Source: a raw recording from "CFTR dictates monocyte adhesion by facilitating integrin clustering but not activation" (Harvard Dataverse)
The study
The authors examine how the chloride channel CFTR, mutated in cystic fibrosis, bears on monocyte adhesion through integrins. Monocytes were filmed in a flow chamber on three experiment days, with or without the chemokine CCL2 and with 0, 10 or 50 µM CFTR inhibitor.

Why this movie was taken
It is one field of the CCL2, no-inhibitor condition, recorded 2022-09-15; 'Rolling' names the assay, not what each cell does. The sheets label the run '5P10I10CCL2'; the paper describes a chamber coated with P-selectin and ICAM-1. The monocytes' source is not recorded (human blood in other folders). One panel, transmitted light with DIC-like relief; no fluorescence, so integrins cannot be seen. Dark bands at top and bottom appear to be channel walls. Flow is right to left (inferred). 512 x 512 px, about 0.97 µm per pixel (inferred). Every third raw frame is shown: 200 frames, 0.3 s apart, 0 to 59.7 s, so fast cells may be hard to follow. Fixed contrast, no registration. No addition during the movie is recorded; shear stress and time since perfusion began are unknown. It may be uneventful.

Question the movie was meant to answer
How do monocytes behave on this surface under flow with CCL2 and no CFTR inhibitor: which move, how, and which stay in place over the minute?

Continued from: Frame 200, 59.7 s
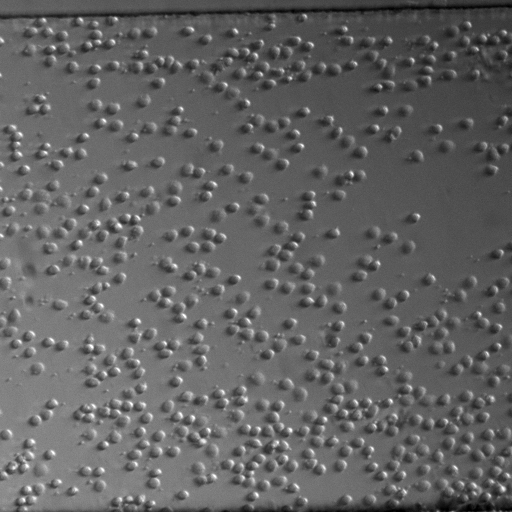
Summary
Monocytes under flow divided between holding fast and travelling along a coated floor that mimics inflamed endothelium. Roughly 80–90% of the cells detected at 0.0 s kept their places to 59.7 s, including the isolated cell beside the empty floor and the midfield trio. ICAM-1-bound integrins probably held them, although no integrin was labelled. A mostly compact minority crept downstream at about 2–5 µm/s, typically near 3, a pace that fits rolling on P-selectin–PSGL-1 bonds that break and re-form; rotation was not resolved.

Travel was intermittent. Single cells paused, let go and were caught again, as at 6.6 s, and at 39.9–41.1 s, when one jumped about 35 µm. Granule-bearing clusters alternated between jams and sudden slips, folding up at 27.0 s, breaking away at about 50 µm/s by 29.7 s and coming apart at 38.1 s. Held cells slowed or deflected the traffic, but many of the cells they stopped left again within seconds. After about 40 s the traffic thinned: cells moving faster than 1 µm/s fell from about 40 at a time to about 25, at nearly the same pace. Movers probably left or stopped faster than others replaced them, rather than the flow failing.

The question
The movie answers this partly. Most monocytes stay, including nearly all the broad, soft-edged ones and about four fifths of the most sharply outlined ones. Movers are mainly compact single cells, which advance slowly (47.1 s), and linked clusters, which slip in bursts (29.7, 54.6 s). Slow travel fits selectin rolling, and a minute's hold fits integrin-supported arrest, but both mechanisms are inferred. In two no-CCL2 fields filmed the same day, only about 5% of cells or fewer held for the minute, which suggests that CCL2 favours holding. The second CCL2 field held only about a third, however, and flow and perfusion time are unknown, so cause is not shown. P-selectin itself can activate integrins in neutrophils under flow [PMC9692129], another possible route. How CFTR contributes needs the inhibitor fields with CCL2.

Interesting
1. Granule-bearing clusters stall, then slip as groups (27.0–29.7, 35.1, 55.5–57.0 s). Platelets might link the monocytes, so that shared drag breaks their floor bonds together. The motion is clear; the platelets are a guess. Stain CD41 and CD14, or deplete platelets, and compare slip frequency.

2. Held monocytes brake passing cells, yet many of these leave again (10.5–12.6, 21.0–24.0 s). Contact may give too little time, or too little signal, for integrins to lock; disturbed flow could also cause the slowing. I am confident of the braking, not its cause. Vary cell density, block L-selectin or PSGL-1, and track dwell times.

3. The emptiest upstream floor stays nearly bare throughout, while the isolated cell at its edge holds. Few cells may land there from the stream, most traffic arriving already on the surface along other paths, or its coating may be poor. The bareness is clear; the cause is uncertain. Image labelled P-selectin and ICAM-1 across the floor, and track where cells first attach from the start of perfusion.

